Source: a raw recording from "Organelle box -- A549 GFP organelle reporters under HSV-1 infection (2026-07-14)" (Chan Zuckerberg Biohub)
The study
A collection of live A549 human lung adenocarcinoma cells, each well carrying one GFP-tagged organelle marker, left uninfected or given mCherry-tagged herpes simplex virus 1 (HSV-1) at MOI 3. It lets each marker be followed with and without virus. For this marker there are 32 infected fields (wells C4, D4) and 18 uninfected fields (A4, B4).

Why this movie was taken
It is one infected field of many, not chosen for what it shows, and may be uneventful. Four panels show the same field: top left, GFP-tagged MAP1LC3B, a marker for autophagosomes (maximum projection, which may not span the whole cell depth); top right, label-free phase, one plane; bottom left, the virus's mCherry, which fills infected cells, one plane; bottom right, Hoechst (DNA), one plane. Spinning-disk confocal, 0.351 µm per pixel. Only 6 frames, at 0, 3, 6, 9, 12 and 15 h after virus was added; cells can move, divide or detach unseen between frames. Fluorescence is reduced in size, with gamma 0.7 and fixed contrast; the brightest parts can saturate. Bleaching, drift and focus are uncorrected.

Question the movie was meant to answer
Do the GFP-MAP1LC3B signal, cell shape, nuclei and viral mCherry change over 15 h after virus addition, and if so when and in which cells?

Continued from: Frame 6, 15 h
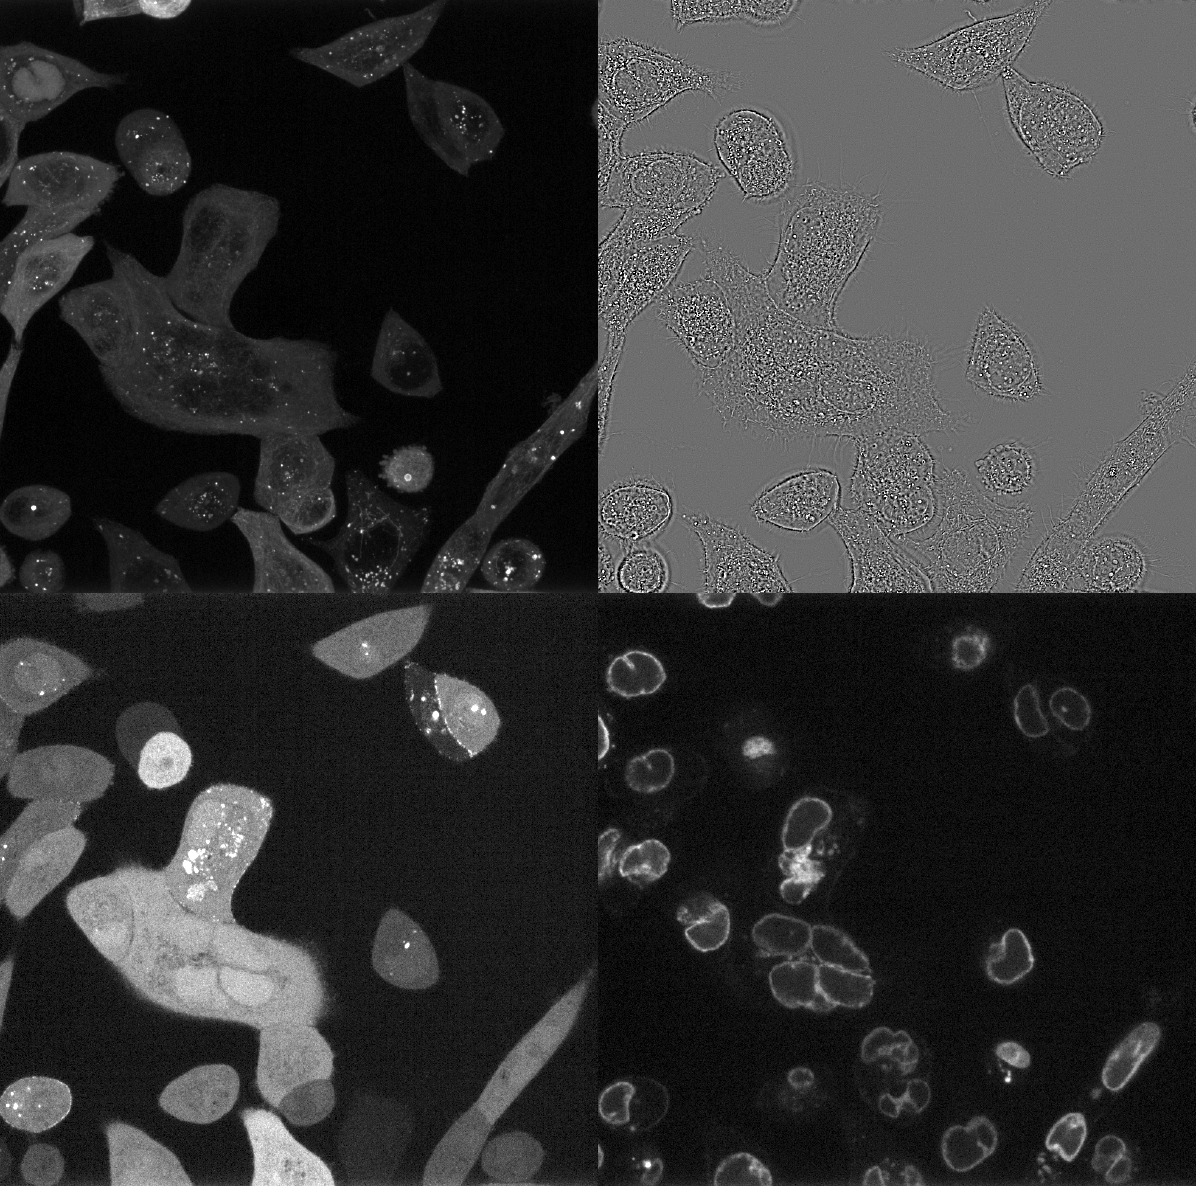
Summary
Autophagy in these A549 cells couples LC3B to autophagosome membranes, and lysosomes then clear them; puncta show the balance, not the flux. At 0 h basal load varied between cells and no mCherry was visible. By 3 h cells were retracting, which recurred in two other infected fields while uninfected cells spread, and two cells with traces of mCherry had hollowing nuclei. Puncta and the diffuse pool were lower, as in some uninfected fields. By 6 h a subset expressed mCherry, while bright puncta had rebounded, most clearly in the central cells. By 9 h most cells were positive. Flat central cells had become one mass with crowded nuclei and even mCherry, probably a syncytium; an elongated neighbour very probably joined it, while a round one kept an outline. Hoechst lay at the rim of many nuclei, consistent with viral replication compartments displacing host chromatin. From 9 to 15 h mCherry generally rose, while puncta in the central mass more than halved. Late infection was asynchronous, and most infected cells stayed attached. One mCherry-negative cell rounded, blebbed and was probably dying.

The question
Largely answered for mCherry, shape and nuclei. Viral mCherry is absent at 0 h, at trace level in two cells at 3 h, present in a subset at 6 h, in most cells by 9 h, and stronger in many by 15 h. Hoechst hollows first in the two earliest cells at 3 h, in many nuclei by 9 h, and in about half by 12–15 h; three uninfected fields show no such rise. Cell-covered area falls from about 50% to 36% by 6 h, while in uninfected fields it rises from about 55% to 80% by 15 h; contraction does not simply track mCherry, and probable fusion follows at 6–9 h. The 3 h LC3B dip is not specific to infection. The 6 h rebound exceeds the uninfected range here but not in every infected field. Diffuse LC3B falls by about 40–45% over 15 h in three infected fields against 0–28% in three uninfected ones, so part of the late dimming goes with infection; reduced reporter synthesis is likely, but unproven. Altered flux cannot be judged without a lysosomal block.

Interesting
1. The upper-left infected cell concentrates diffuse LC3B in its nucleus at 15 h (nuclear-to-cytoplasmic ratio about 2), having excluded it at 12 h. A few cells in two other infected fields do the same by 15–18 h. Because LC3 normally crosses the envelope slowly (PMC2843706) and leakage alone would only equalise the pools, nuclear retention or altered transport is likely. The shift is clear, its cause is not. Test with frequent imaging, free-GFP and NLS/NES reporters, and lamin staining.

2. The two round cells touch throughout, yet from 6 h one is bright in mCherry and the other stays faint. At 9 h the faint cell has the more hollow nucleus, so it is probably infected too, with reporter output uncoupled from nuclear remodelling; low viral dose or restricted late expression are guesses. I am confident of the difference. Test with single-cell viral RNA, ICP4 staining and interferon-pathway inhibition.

3. The upper neighbour of the central mass probably formed from three cells, one already holding ragged chromatin at 0 h. That DNA persists beside a hollow nucleus, and large mCherry foci gather around it at 12–15 h. An infected cell may have fused with or engulfed a damaged one, placing mCherry in degradative compartments. I have moderate confidence in the merger and low confidence in the compartment. Test with z-stacks, LAMP1 staining and differently labelled co-cultures.

